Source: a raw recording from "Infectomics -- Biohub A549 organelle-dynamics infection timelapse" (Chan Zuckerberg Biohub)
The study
Live A549 human lung adenocarcinoma cells carrying a fluorescent organelle reporter and a viral-infection sensor are filmed by correlative label-free and light-sheet microscopy (Mantis), uninfected or infected with a flavivirus. For this marker the conditions are uninfected (9 fields, A1) and Zika virus at MOI 5 (9 fields, B1).

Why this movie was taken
It is one field of the uninfected control, with no virus or vehicle added, for comparison with the Zika well. Top: fluorescence, green = SEC61B (endoplasmic reticulum), magenta = mCherry infection sensor. From general knowledge, not the record, such sensors are anchored in the ER and move into the nucleus once cut by the viral protease. Bottom: label-free phase of the same field, one plane. 55 frames, 30 min apart, from 3 h to 30 h after the other wells were infected (taking the archive's time as the first frame); 0.186 µm per pixel. Fluorescence is a projection that may not span the whole cell depth, at gamma 0.7 with fixed contrast; the brightest parts can saturate. Bleaching, drift and focus are uncorrected. Fields of one well may overlap. The field was not chosen for what it shows and may be uneventful.

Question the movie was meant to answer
Without virus, do the ER marker, the sensor's location and brightness, and the cells' shape, number and movement change over about 27 h, and how?

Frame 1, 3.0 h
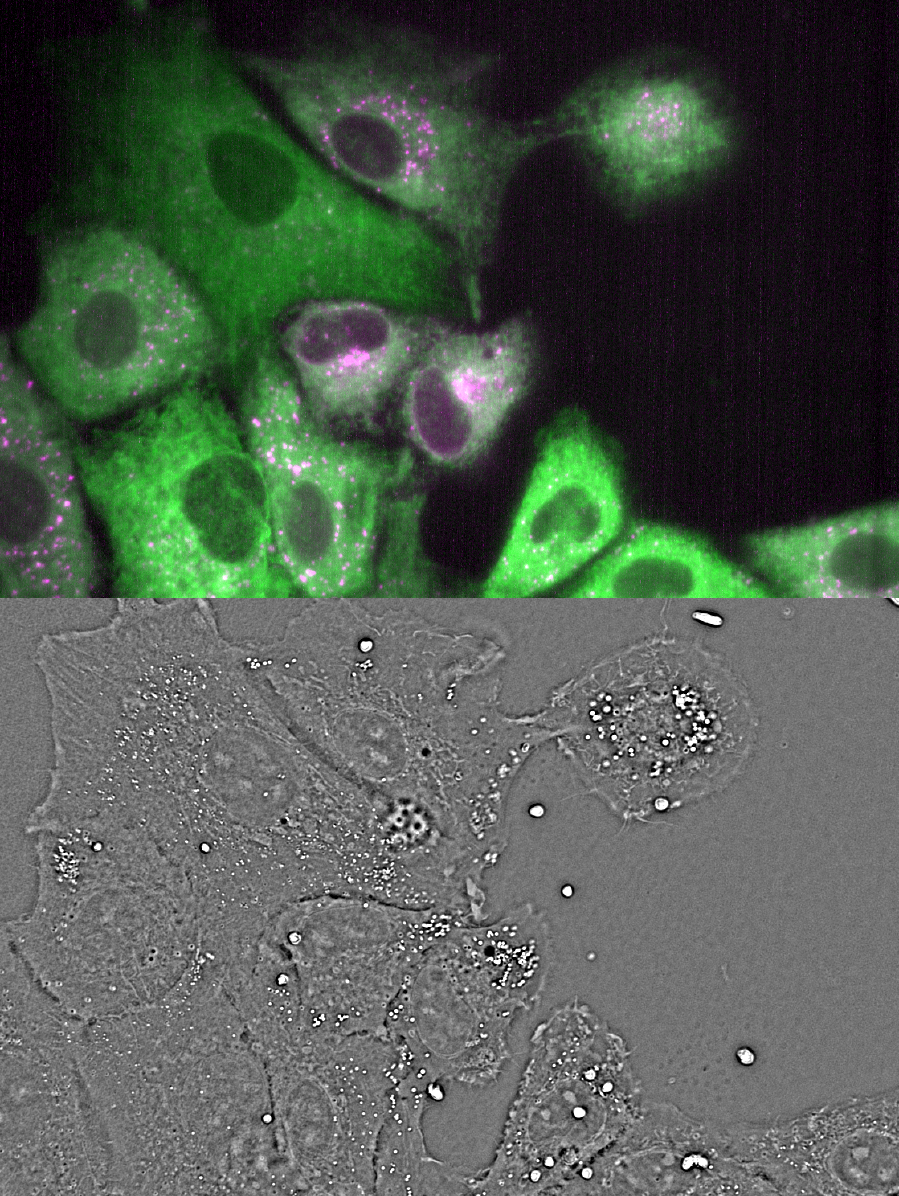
These are A549 lung adenocarcinoma cells, an epithelial-derived line, growing as a loose sheet beside bare substrate. SEC61B, a subunit of the ER translocon, where new secretory and membrane proteins enter the ER, marks a network that fills each cytoplasm and outlines the nuclear envelope, leaving nuclei darker. Its level differs widely between cells, probably through uneven reporter expression. The mCherry sensor should stay tethered to the ER and enter the nucleus only after viral protease cuts it; with no virus here, the film tests how stable that baseline is.

The cells now look healthy: they are spread flat, with intact oval or indented nuclei, visible nucleoli in phase and thin edges facing the gap, and one at the top right keeps a thin link to its neighbour. Most sensor signal sits in cytoplasmic puncta rather than a reticular pattern, perhaps because acid-resistant mCherry accumulates in lysosomes. Two adjacent central cells, possibly sisters, instead concentrate it beside the nucleus, where Golgi and lysosomes commonly gather, and their nuclei carry a faint sensor haze. Without virus, that haze can't mean infection; it may reflect high expression, leaky cleavage or out-of-focus light, and it sets the background for judging the Zika well. The refractile granules in phase are probably lipid droplets or other vesicles.

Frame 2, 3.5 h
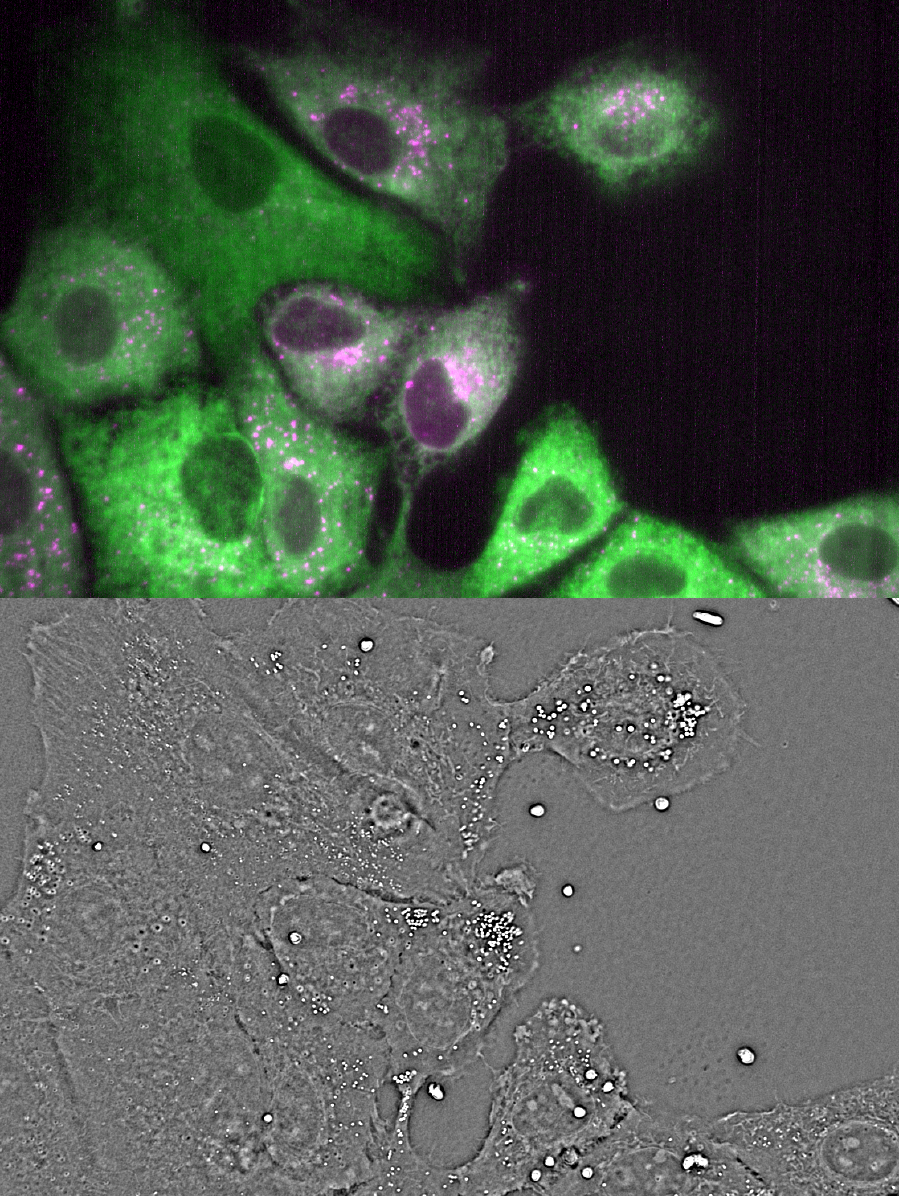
The cells are remodelling their contacts at the free edge, as motile A549 cells commonly do, although they haven't clearly advanced. The whole field has shifted about 3 µm, since a small speck on bare substrate moved with the sheet, so the shift of the left-hand cells is mostly shared displacement. Beyond that shift, the isolated cell has drawn closer to its neighbour, and in phase their thin link is now a broad, concave bridge containing granules.

Below the two central cells, a wide, dim process has narrowed to a strand, opening bare substrate on both sides. Actomyosin contraction with partial loss of adhesion would probably produce this. At the strand's upper end, the right-hand central cell's ER opens into a coarse mesh, as thin, stretched cytoplasm would allow.

This cell's sensor cluster now extends along the nuclear indentation, suggesting rearranged Golgi or endolysosomal membranes. Its nuclear haze hasn't clearly increased, so baseline sensor localization holds so far.

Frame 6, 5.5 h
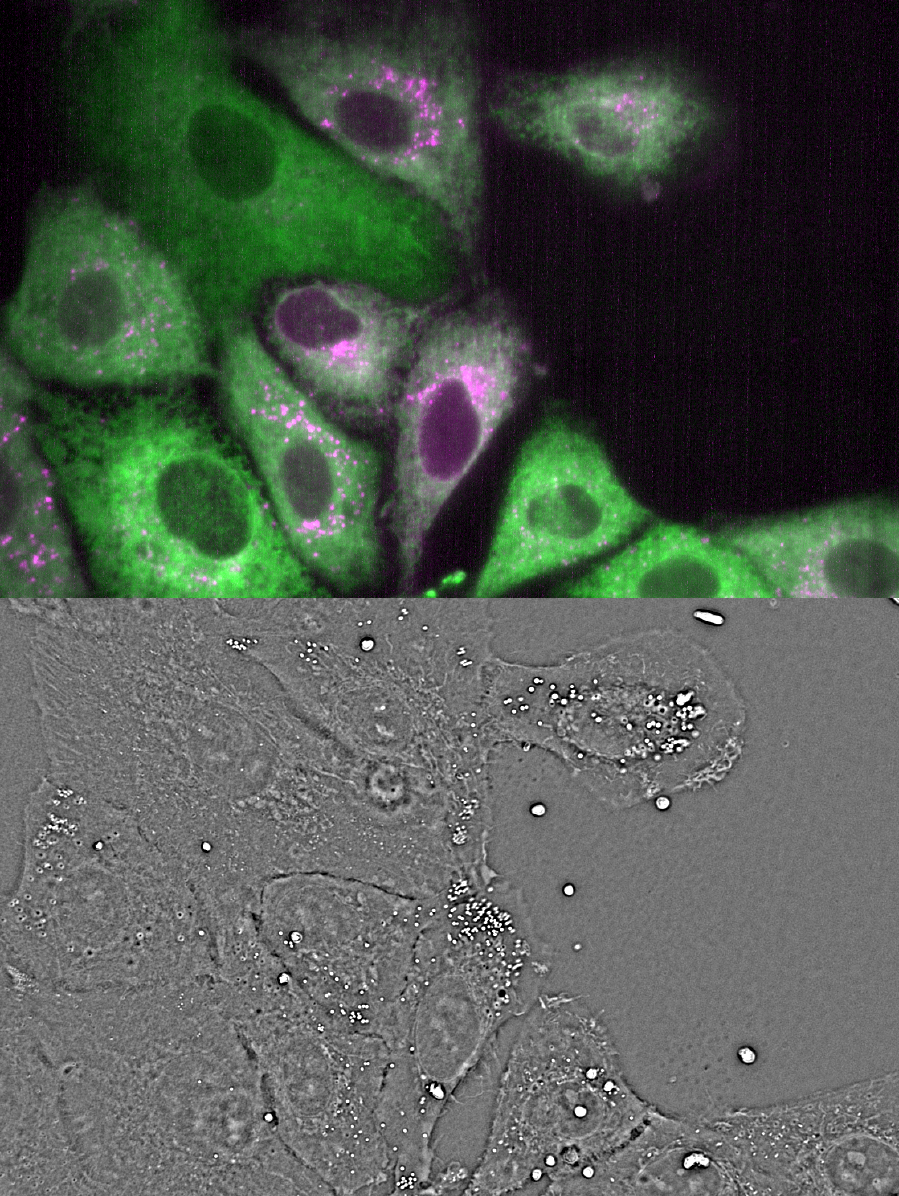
The right-hand central cell has moved its body into the strand below it, so that strand now looks more like a site of advance than of failing adhesion. The SEC61B network followed by 4.5 h, turning the coarse mesh into a continuous taper, and the substrate gap beside it narrowed. The nucleus moved the same way and lost its indentation as it lengthened, probably because actomyosin tension and confinement reshaped it, while its sister-like neighbour's nucleus became more lobed.

Elsewhere, the isolated cell now meets its neighbour across a broad front and ruffles at its opposite margin. The lower punctate cell has narrowed, with its sensor puncta gathered mainly at either end of the nucleus, consistent with lysosomes travelling on microtubules.

The right-hand central nucleus looks more strongly sensor-tinted than at 3.5 h, but its sensor level is no higher. The SEC61B signal over it has roughly halved, so the same haze is less masked by ER. The apparent nuclear puncta at 4.0 h reflect channel misregistration, not relocalization; the other cells largely keep their cytoplasmic puncta.

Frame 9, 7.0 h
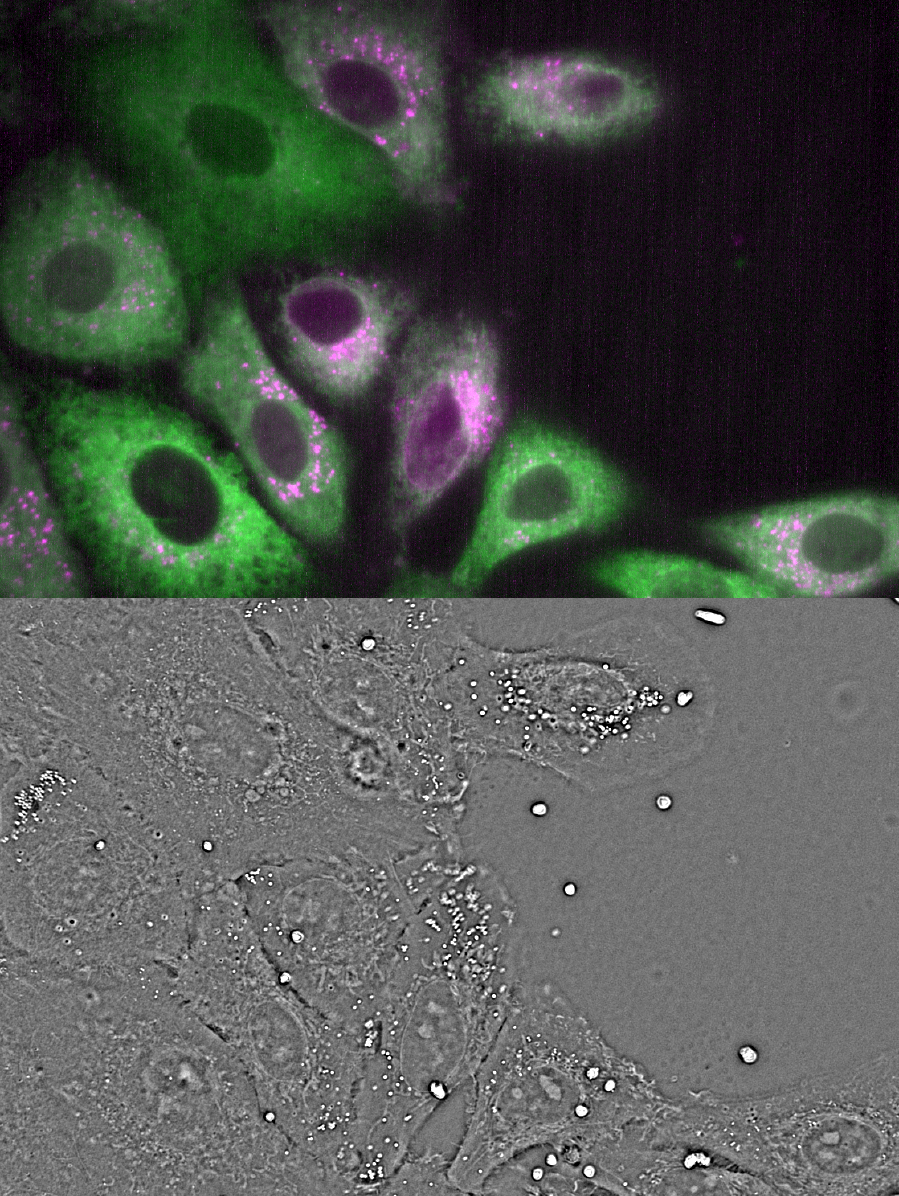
The cells are sealing the substrate gap between the right-hand central cell and its lower-right neighbour. Phase shows their margins meeting from the top down, leaving only a small bare pocket. The central cell's free edge ruffled at 6.0 h and then calmed, while its tight granule cluster spread along the cell body, probably by microtubule transport. The isolated cell similarly replaced its ruffles with a smooth, thin lamella, and its granules regrouped around the nucleus. ER stays in the thicker cell body, as expected where actin fills the lamella.

The left-hand central nucleus has changed from lobed to compact and oval, so its earlier deformation was at least partly reversible, perhaps as cortical tension shifted.

SEC61B's apparent retreat from cell margins is probably a change in optical depth, because phase still shows thin cytoplasm there. This also limits comparisons of nuclear haze: the right-hand central nucleus looks patchier under overlapping ER, without convincing sensor entry. Elsewhere the sensor remains in cytoplasmic puncta.

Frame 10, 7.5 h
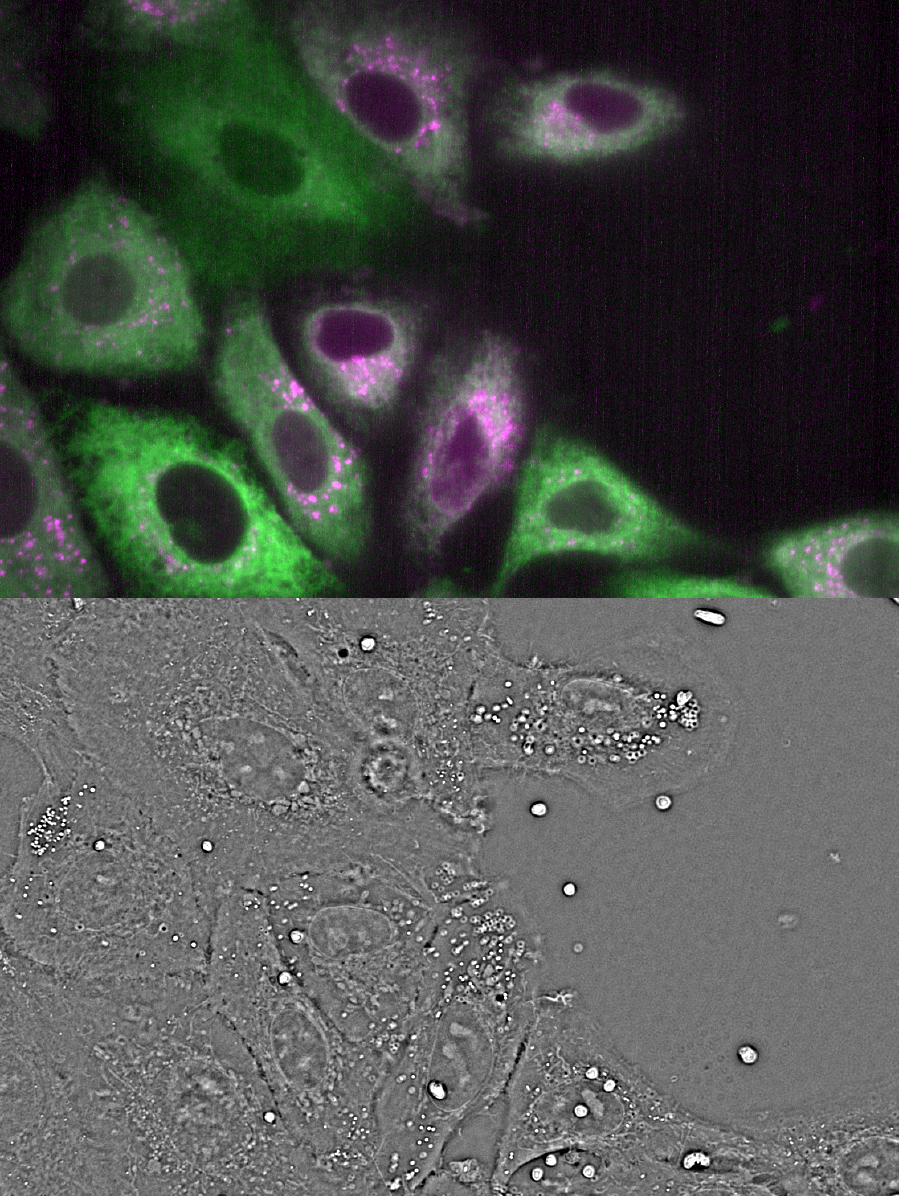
The sheet makes mainly local adjustments here, because most of its apparent advance is a common displacement of the field of about 5 µm: cells on both sides of the gap shift together, new cells enter at the opposite edges, and a small speck on bare substrate moves with them. The large refractile particles stay fixed even beneath cells, so they're an unreliable substrate reference.

Relative to its neighbours, the lower-right cell has moved away from the right-hand central cell and tapers toward the far-right cell, so the bare pocket persists and sealing has stalled.

The left-hand central nucleus has flattened beside its sensor cluster, with phase confirming the lengthened outline. Cytoskeletal tension or crowded perinuclear organelles probably deform it. Granules now appear ring-like, likely from focus. The sensor remains mostly in cytoplasmic puncta, with no convincing increase in nuclear signal.

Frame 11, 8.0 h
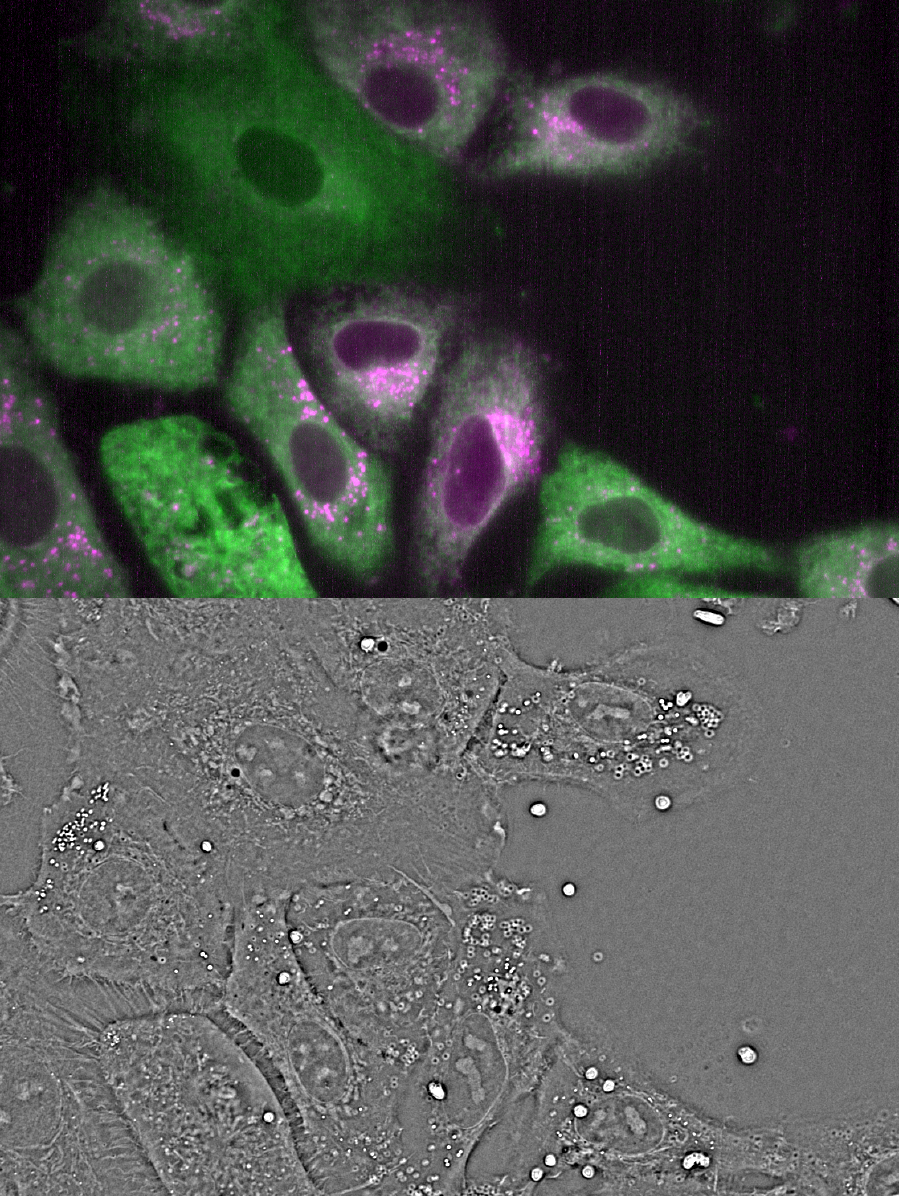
The brightest SEC61B cell, at lower left, has probably entered mitosis. Its large, dark nucleus at 7.5 h has lost its outline in both channels, and ER and sensor puncta now occupy much of that region. Nuclear-envelope breakdown would do this, with nuclear-envelope membrane merging into the ER network. The irregular ER-poor streaks left inside may be where condensed chromosomes or the forming spindle exclude membrane, though DNA isn't labelled.

The same cell has pulled in its margins, leaving fine strands across the gaps to its neighbours in phase. These look like retraction fibres, which in other mitotic cells keep a contracting cell anchored as its adhesions loosen. Detachment or early death could also contract it, but I see no blebbing; later division would settle this.

The left-hand central nucleus is now indented around its sensor cluster. The right-hand one is smooth again, and its haze looks more even with less overlying ER, without convincing sensor entry.

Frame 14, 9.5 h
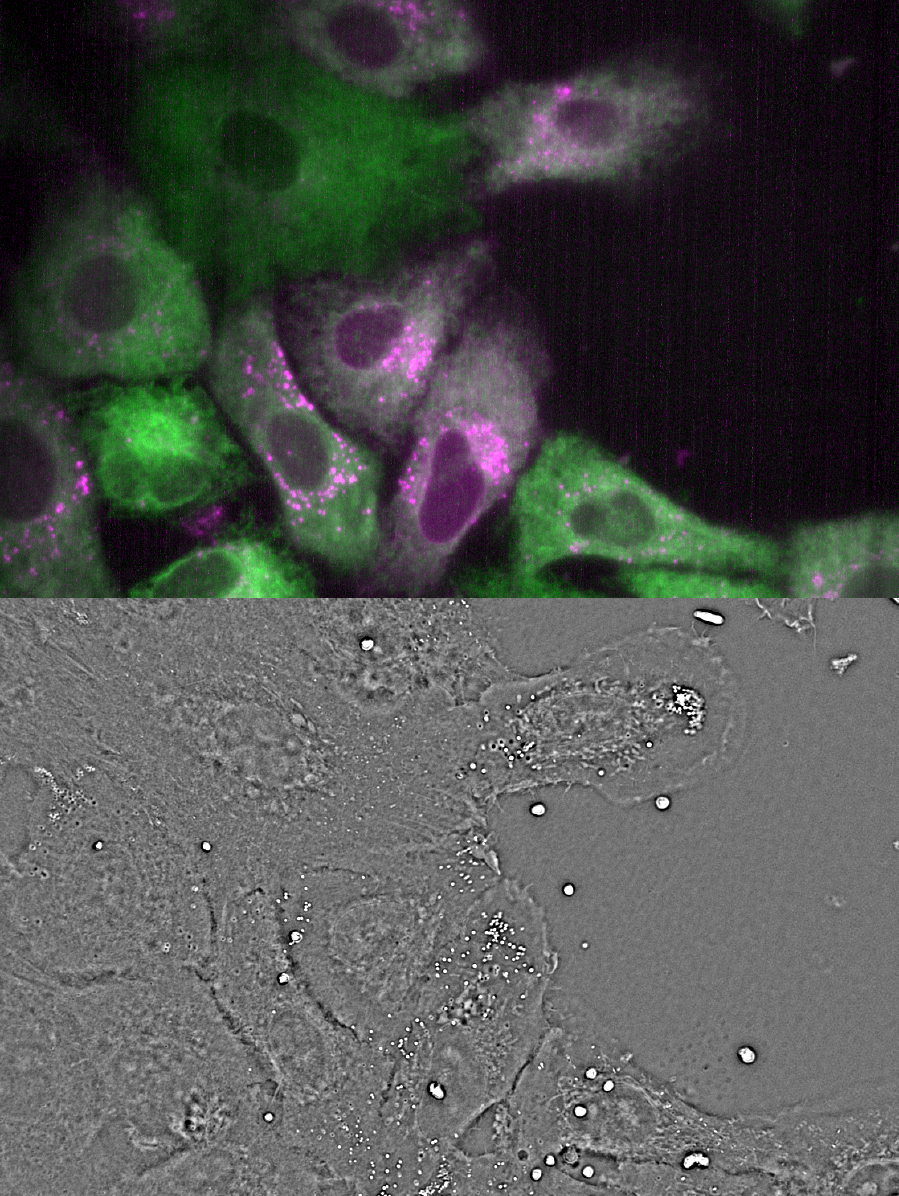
The brightest SEC61B cell has divided, confirming mitosis. By 8.5 h it had contracted into a compact oval held by radiating retraction fibres, its ER around a central zone that chromosomes and spindle probably occupied. By 9.0 h two daughters lay apart, each with an ER-lined, darker nucleus, so the envelope broke down and re-formed within about 1.5 h. Both are now respreading with frayed ER margins, their nuclei enlarging, probably by import and chromatin decondensation. Neither nucleus concentrates sensor, so this division left no false infection signal. A sensor-bearing, SEC61B-poor patch between them may be a midbody remnant or debris.

The left-hand central cell has extended toward the free edge, while its nucleus rounded and its sensor cluster shifted to the gap-facing side, as in polarizing cells. Its nuclear haze looks paler only because more ER signal overlies it; the sensor level there has not fallen. The right-hand nucleus is indented again and keeps its haze. Nuclei fade in phase as focus drops toward the basal surface, so this isn't nuclear loss.

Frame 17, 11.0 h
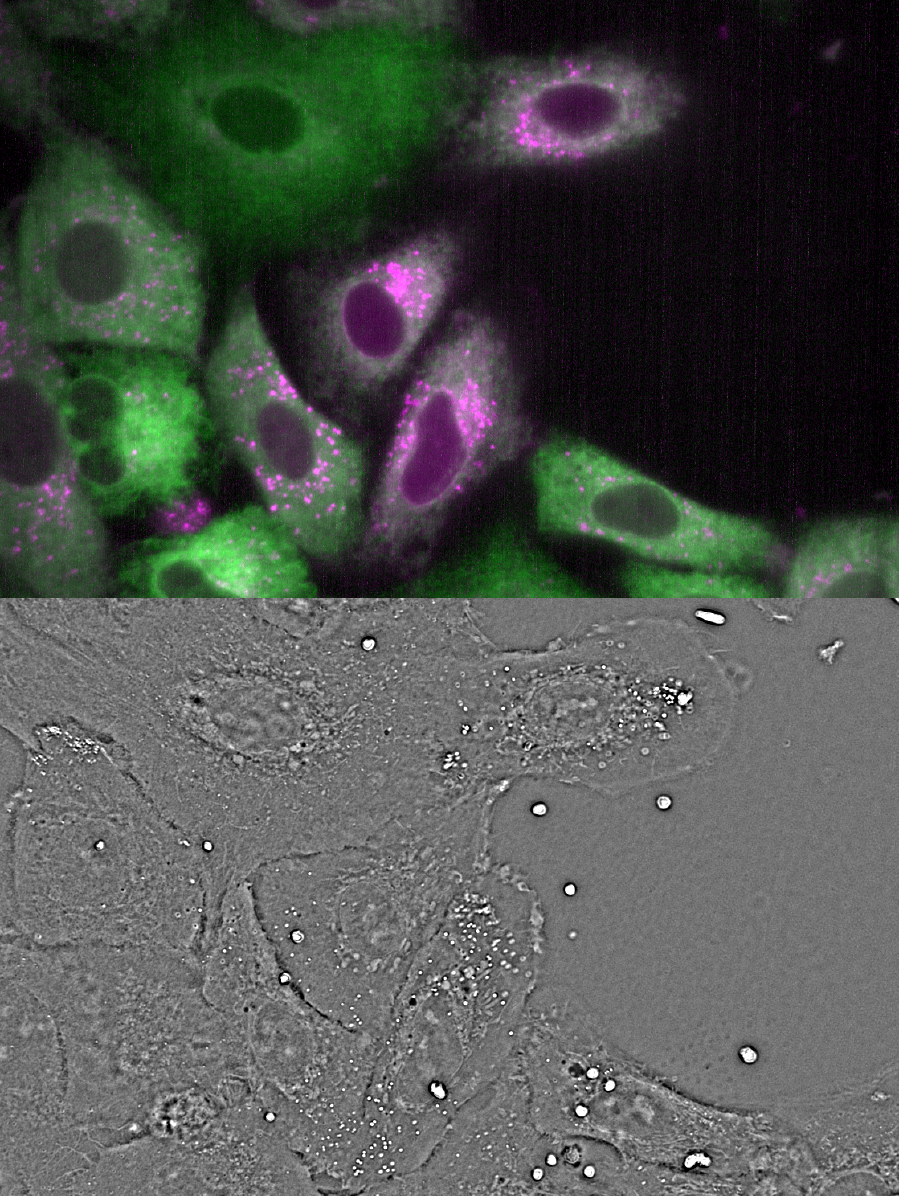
The sheet has closed the stalled pocket beside the lower-right cell: a dim SEC61B cell enters from below, and phase shows its lamella rising by 10.5 h, then continuous cytoplasm across the former bare patch. The left-hand central cell extended an ER-filled process toward the isolated cell by 10.0 h, then its ER appeared to retreat by 11.0 h, although phase still shows thin cytoplasm there. Its sensor cluster compacted on the upper, gap-facing side of the nucleus. The right-hand nucleus pinched into two lobes and recovered, so this was reversible deformation, not division.

Nuclei look crisper at 11.0 h, probably from a shift in optical depth. An even sensor haze persists where SEC61B is low, in the isolated cell too, where it has been visible since about 7.5 h. The haze stays at a similar level while overlying ER signal falls several-fold, which favours a small nuclear sensor pool without virus, perhaps leaky cleavage, over spill from cytoplasm alone.

The upper daughter's nucleus is lobed, perhaps from uneven reassembly. The patch between daughters is granular and several micrometres across, so cell debris is likelier than a midbody remnant.

